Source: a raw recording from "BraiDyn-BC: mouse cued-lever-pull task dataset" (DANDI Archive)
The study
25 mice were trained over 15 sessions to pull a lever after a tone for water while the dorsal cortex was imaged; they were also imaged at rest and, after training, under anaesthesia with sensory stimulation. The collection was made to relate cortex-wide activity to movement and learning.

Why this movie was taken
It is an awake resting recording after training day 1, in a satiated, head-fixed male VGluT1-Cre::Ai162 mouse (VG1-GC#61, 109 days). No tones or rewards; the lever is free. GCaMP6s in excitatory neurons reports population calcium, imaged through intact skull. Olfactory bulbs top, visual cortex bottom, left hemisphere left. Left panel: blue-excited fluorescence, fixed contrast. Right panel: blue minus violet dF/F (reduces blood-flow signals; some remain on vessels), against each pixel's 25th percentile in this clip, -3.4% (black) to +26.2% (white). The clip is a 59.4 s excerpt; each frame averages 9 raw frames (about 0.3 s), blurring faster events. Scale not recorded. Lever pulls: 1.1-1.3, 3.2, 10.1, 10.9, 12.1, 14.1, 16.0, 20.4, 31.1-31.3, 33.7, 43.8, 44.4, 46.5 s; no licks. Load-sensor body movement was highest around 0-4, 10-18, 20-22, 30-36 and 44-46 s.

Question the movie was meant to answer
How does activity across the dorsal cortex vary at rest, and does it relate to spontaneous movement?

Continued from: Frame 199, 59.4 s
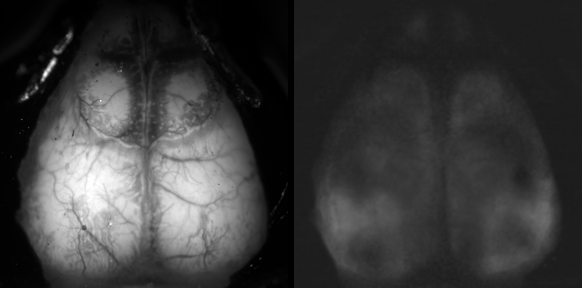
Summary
The dorsal cortex works as a set of linked excitatory populations. Callosal fibres and shared thalamic drive probably make the hemispheres co-vary, while arousal and sensory feedback change which areas dominate; GCaMP6s outlasts the spikes. The first movement bout (0-4 s) brought broad posterior activation, with visual cortex above 20% by 3.0 s. Later bouts mostly activated limb, trunk and parietal cortex, pull by pull (10-17, 21.0, 31.5-33.9 and 44.1-45.0 s), though visual cortex also surged at 21.9 and 34.2 s.

Away from the bouts, the network moved between lulls (25.2, 29.4, 43.5 s), small paired patches (9.6, 39.6, 58.5 s) and brief surges of visual and frontal cortex (24.3, 26.1, 40.8, 50.4, 53.4 s). Frontal activity often peaked 0.3-0.9 s after visual activity (22.8, 26.7, 41.1, 53.7 s), but it could also rise alone (52.2 s), first (48 s) or together with it (59.1 s). Many surges halved in about 0.3 s, fast for GCaMP6s. Raw fluorescence rose and fell with them and the image shifted by only about a tenth of a pixel, so they are mainly calcium; the fast decay is unexplained.

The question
Resting activity is largely bilateral but regionally structured, and it reorganises within seconds. Its relation to movement depends on the area. Over two-second periods, body load went with limb-trunk activity (rank correlation 0.65), not with visual activity (0.06), and inversely with frontal activity (-0.63). Pulls made from a quiet limb cortex (1.1, 10.1, 14.1, 16.0, 20.4, 31.1, 43.8 s) were followed within about 0.6 s by a bilateral limb rise, which fits sensory feedback; a second resting mouse shows the same sequence. The 46.5 s pull gave none, and a similar rise at 56.7 s came without a pull, so body movement may matter more than the lever. Strong visual-frontal surges occurred without pulls (26.1, 40.8, 50.4 s). Face, eye and pupil movements are unmeasured, sinus flashes show that blood or brain motion reaches the vessels, and one excerpt cannot establish cause.

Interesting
1. Visual surges can be lopsided, and the stronger side switches (left at 21.9 and 50.4 s, right at 40.8 s), while frontal and limb pairs stay nearly equal. Other work also found ongoing activity less bilateral in monocular visual cortex (PMC6510533). I am fairly sure of the switching, but unsure whether eye movements or separate hemispheric drive cause it. Eye tracking and recording in darkness would test it.

2. Frontal surges leave limb-trunk cortex near baseline, whereas movement gives the reverse pattern (32.1, 44.7 s). Two networks may compete, or simply receive different inputs. Confidence is moderate; correlations across sessions after regressing out face movement would test it, and silencing one network would test competition.

3. The olfactory bulbs brighten with body movement more closely than any cortical area measured (rank correlation 0.82). Sniffing during movement could activate VGluT1-expressing mitral and tufted cells. Confidence in the link is moderate, in the cause low, because the bulbs are dim and blood signal could contribute. Respiration recording and a GFP control mouse would help.

